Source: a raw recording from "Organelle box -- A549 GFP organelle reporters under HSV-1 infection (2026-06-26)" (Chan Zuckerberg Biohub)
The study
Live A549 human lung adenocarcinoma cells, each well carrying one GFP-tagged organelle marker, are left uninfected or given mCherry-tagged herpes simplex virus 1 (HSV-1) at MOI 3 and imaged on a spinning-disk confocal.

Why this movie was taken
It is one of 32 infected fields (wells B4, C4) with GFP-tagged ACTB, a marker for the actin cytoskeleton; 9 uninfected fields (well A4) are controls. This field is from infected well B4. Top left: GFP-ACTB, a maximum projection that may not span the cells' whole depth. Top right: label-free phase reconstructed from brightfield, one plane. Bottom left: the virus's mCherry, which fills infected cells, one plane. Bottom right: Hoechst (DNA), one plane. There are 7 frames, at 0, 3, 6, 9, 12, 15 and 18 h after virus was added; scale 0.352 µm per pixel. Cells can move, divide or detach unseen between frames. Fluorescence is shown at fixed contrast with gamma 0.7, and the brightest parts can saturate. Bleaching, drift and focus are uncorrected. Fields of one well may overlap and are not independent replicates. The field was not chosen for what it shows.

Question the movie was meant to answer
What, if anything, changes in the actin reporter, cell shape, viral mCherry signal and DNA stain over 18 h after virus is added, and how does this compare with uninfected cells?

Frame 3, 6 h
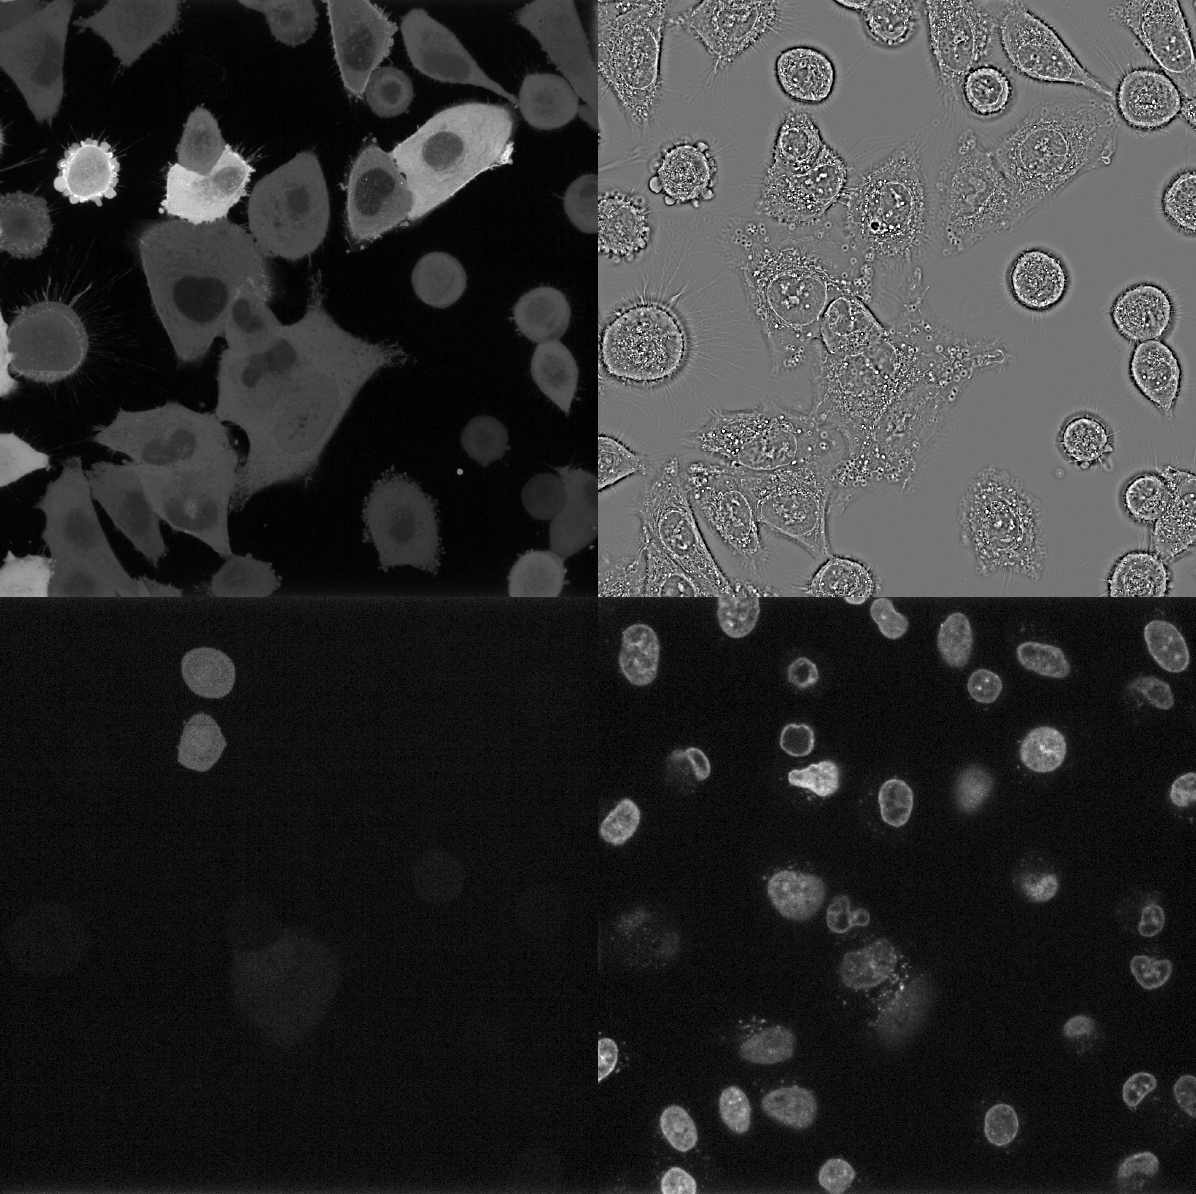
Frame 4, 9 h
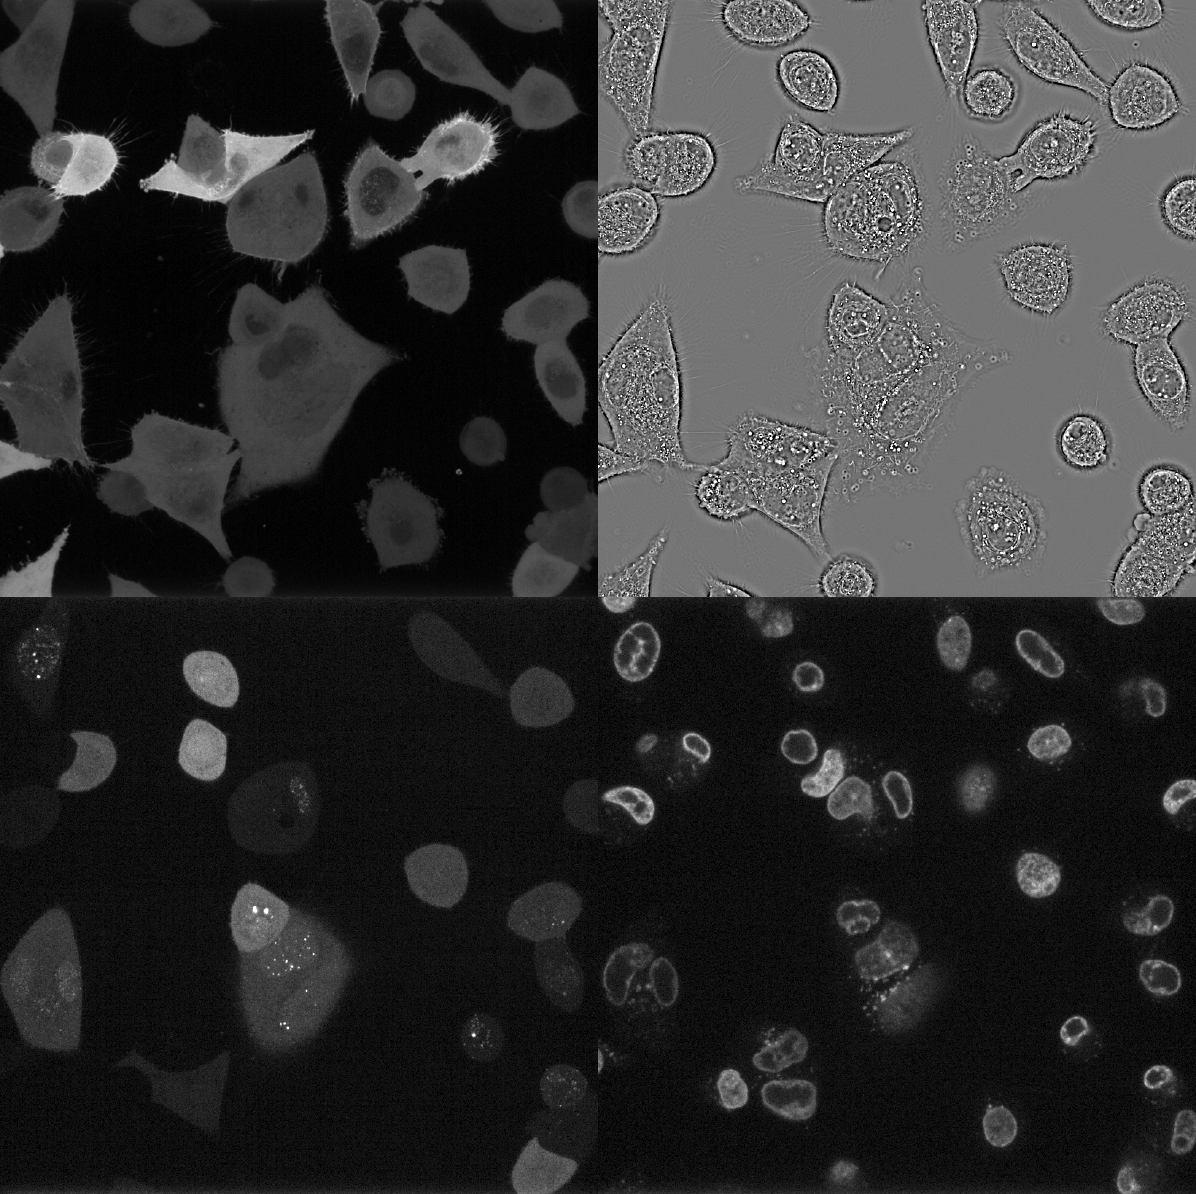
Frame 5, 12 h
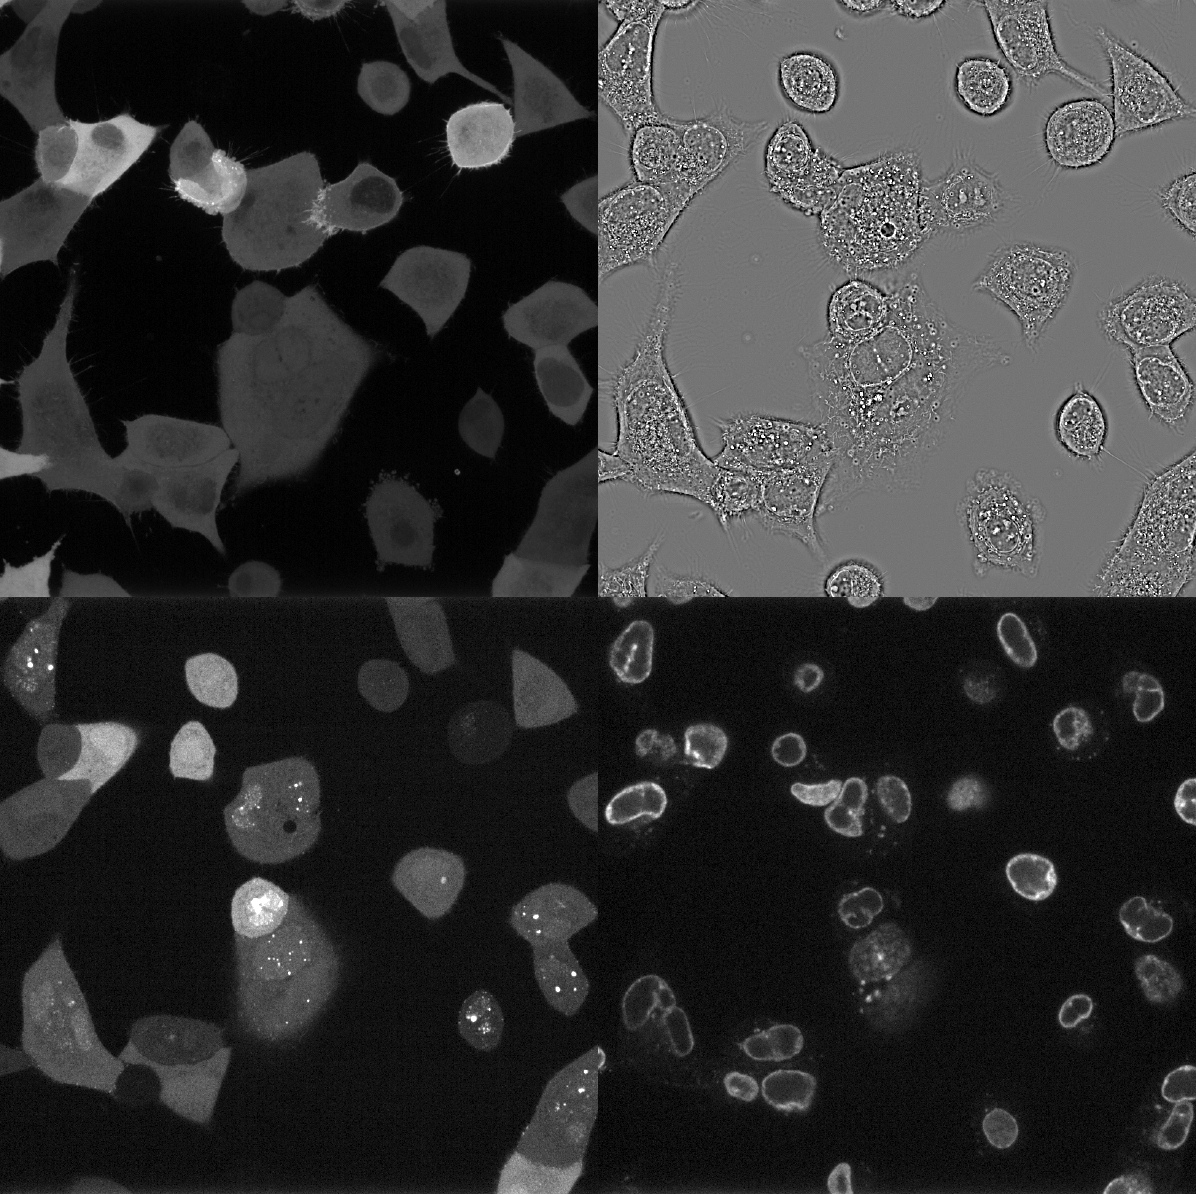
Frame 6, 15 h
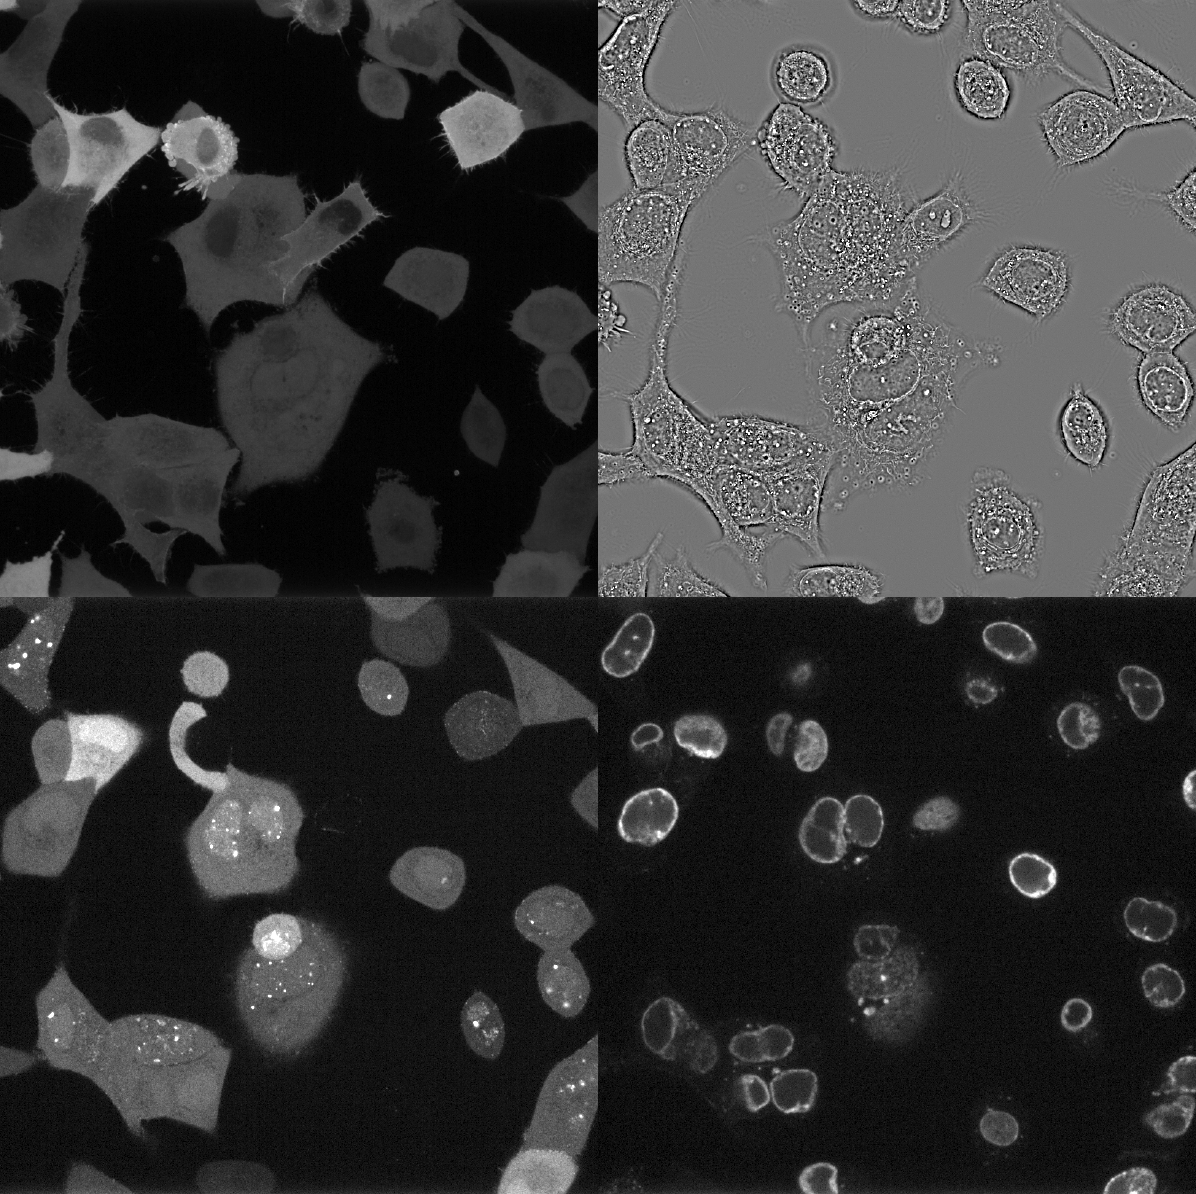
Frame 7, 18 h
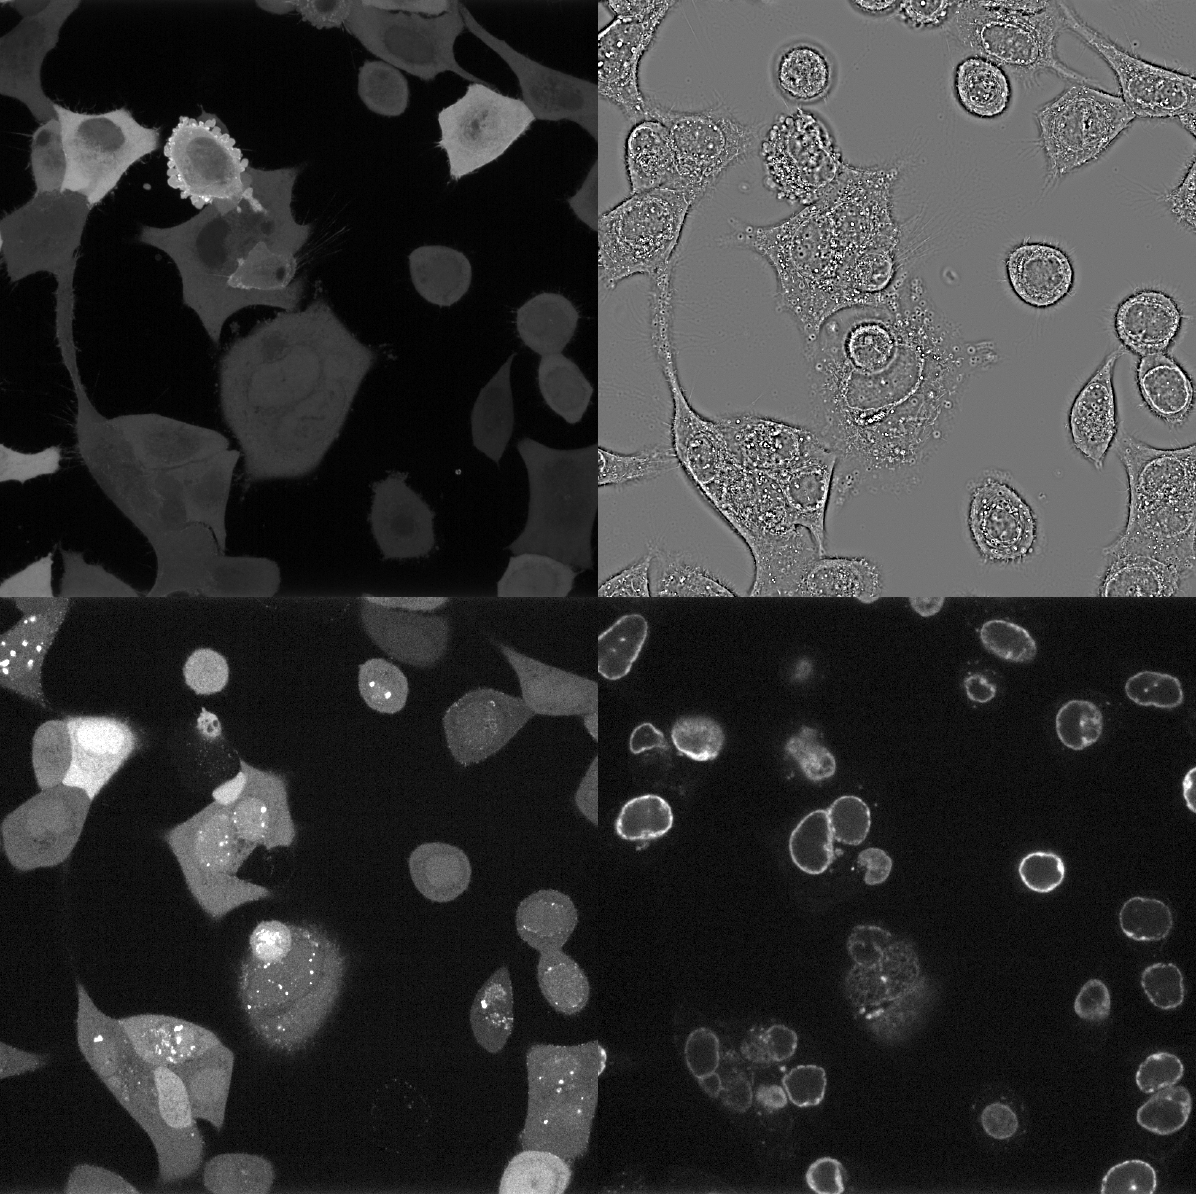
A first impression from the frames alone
A small infected cell persists as a distinct round body inside the outline of a larger infected cell. Seen: a small cell beside the large central cell at 3 h lies within its outline later; by 15-18 h a round, sharply bounded body with much brighter mCherry sits there, phase shows a ring-like border, and the neighbouring nucleus is indented. GFP-ACTB is dimmer at its centre even in projection, whereas stacked cells should add signal. Inference: entosis-like internalisation or a deep pocket. The unequal mCherry argues against freely mixed cytoplasm. Another compact cell near it at 3-6 h may instead have fused with the same large cell, so fusion and cell-in-cell could coexist. Overlap is not excluded.

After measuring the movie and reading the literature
Rounded infected cell presses into a larger neighbour
One small herpes-infected cell rounds up, shrinks and presses into the edge of a larger infected neighbour, denting its nucleus while staying a separate cell, but these images cannot tell whether it is swallowed, held in a pocket or lying partly across it.

The test that would settle this, z-sections with a membrane marker, cannot be run here, and the substitute I built for it failed its control. What follows concerns one cell pair.

The small cell is real and separate. At 3 h two small cells with lobed nuclei sit beside the large central cell. By 6 h the lower one has lost its boundary and its nucleus shares even GFP and mCherry with the large cell, as expected after fusion. The upper one never merges. From 9 h it carries about twice, later at least 2.6 times, the large cell's mCherry, with a sharp edge, and keeps its own Hoechst-ringed nucleus. It is not a host nucleus.

It does not lie inside the large cell from the start. At 9 and 12 h it forms the outer margin. Between 12 and 15 h it moves within the projected outline, and from 12 to 18 h its cross-section falls from 312 to 170 µm2. The share of it within the convex hull of the neighbouring nucleus rises from 0.2% to 24%, so it presses into that nucleus. The nucleus's solidity hardly changes and its mask is imperfect, so this is moderate evidence.

Is it enclosed? Host mCherry borders 58% and host GFP 79% of it at 15-18 h. I first read this as an open side. Nuclei, which are surrounded by cytoplasm, score 0.6 or less in 24 of 50 readings, so the figure cannot exclude closure, or show it.

The projection limits matter. A maximum projection of unknown depth can place a cell lying across another within its outline. It does not add layers, so the reader's argument from signal is wrong. The central GFP dip does argue against a full-brightness host layer there, if the projection reached it. mCherry and DNA are single planes.

Similar cupped cells appear by eye once in C_4_4 and twice in B_4_2, giving 4 pairs in 3 of 4 infected fields, and in neither of two uninfected movies. Controls have no mCherry to show borders, so that contrast is weak.

Entosis in uninfected adherent cells shows the same round inner cell and displaced crescent nucleus, with closure proved (PMC5624876), and rounding can drive it (PMC5505699). I found no report for HSV-1 in a small open search. Best reading: pocket 40%, overlap 28%, complete internalisation 25%. That infection causes it is untested. The archived 3D stacks named in the record could decide.

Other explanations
1. Simple overlap, with the small cell on or under the large cell's thin edge (28%). For: on the left side host GFP is present where host mCherry is absent, so host cytoplasm there lies out of the mCherry plane. Against: the nuclear dent in a single plane, and the central GFP dip, which a full-brightness host layer within the projected depth would fill. A thin layer, or one outside that depth, would not.
2. Complete internalisation, entosis-like (25%, raised after the control). For: round shrinking body, dented nucleus, phase ring, host GFP around 79% of the perimeter. Against: only a 1-2 µm host GFP rim at the upper left, no clear vacuole, no fading by 18 h. The missing mCherry border does not count against it.
3. Bright body is a host nucleus with concentrated mCherry (<2%). Rejected by tracking and its own Hoechst ring; this mimic does occur in C_4_14.
4. Cytoplasmic bridge or beginning fusion (5%). Against: sharp mCherry step for 9 h.

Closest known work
Nearest: PMC5624876 (opened, passages): entosis in adherent A431 and MCF7; 1.5-2% of cells; rounded inner cell, host nucleus crescent-like and pushed aside, a cavity then closed by a flat protrusion. Same: round cell, dented nucleus, cup. Differs: uninfected, closure shown by electron microscopy. Left as new: only that a similar arrangement occurs between HSV-1-infected A549 cells, one next to a possible fusion.
PMC5505699 (opened, passages): mitotic rounding drives entosis; shows partial and complete structures. Differs: mitosis, not infection.
PMC8885815 (opened, passages): reversible cell entrapment, RPE1 with MDA-MB-231. Differs: no virus, other cells.
PMC5676043 (opened, word search only): HSV-1 single-cell time-lapse; no relevant passage returned.
PMC4648412 (opened, word search only): no match for A549.
PMC10374626 (not opened, abstract only): HSV-1 cell-to-cell variability; the excerpt seen does not mention cell-in-cell.
No paper on HSV-1 and cell-in-cell was found in ten searches, open titles and abstracts only.

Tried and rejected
A ray-based edge finder caught puncta inside the body and gave a false 75% mCherry border at 18 h; replaced by a mask-contour measure. That measure then failed its own control: nuclei, enclosed by definition, scored 0.6 or less in 24 of 50 readings, so my earlier use of 58% as evidence against closure was withdrawn. Masks for B_4_2 at 15 h and C_4_4 at 12 and 15 h leaked or failed, so those cases rest on images alone. The bright disc in C_4_14 was rejected as the cell's own nucleus in a dark halo. The crescent mCherry cell in the main field at 15-18 h is a bright-GFP cell over or against a mCherry-positive one; not counted. Formal counts with equal visibility in controls and z-sections could not be made.

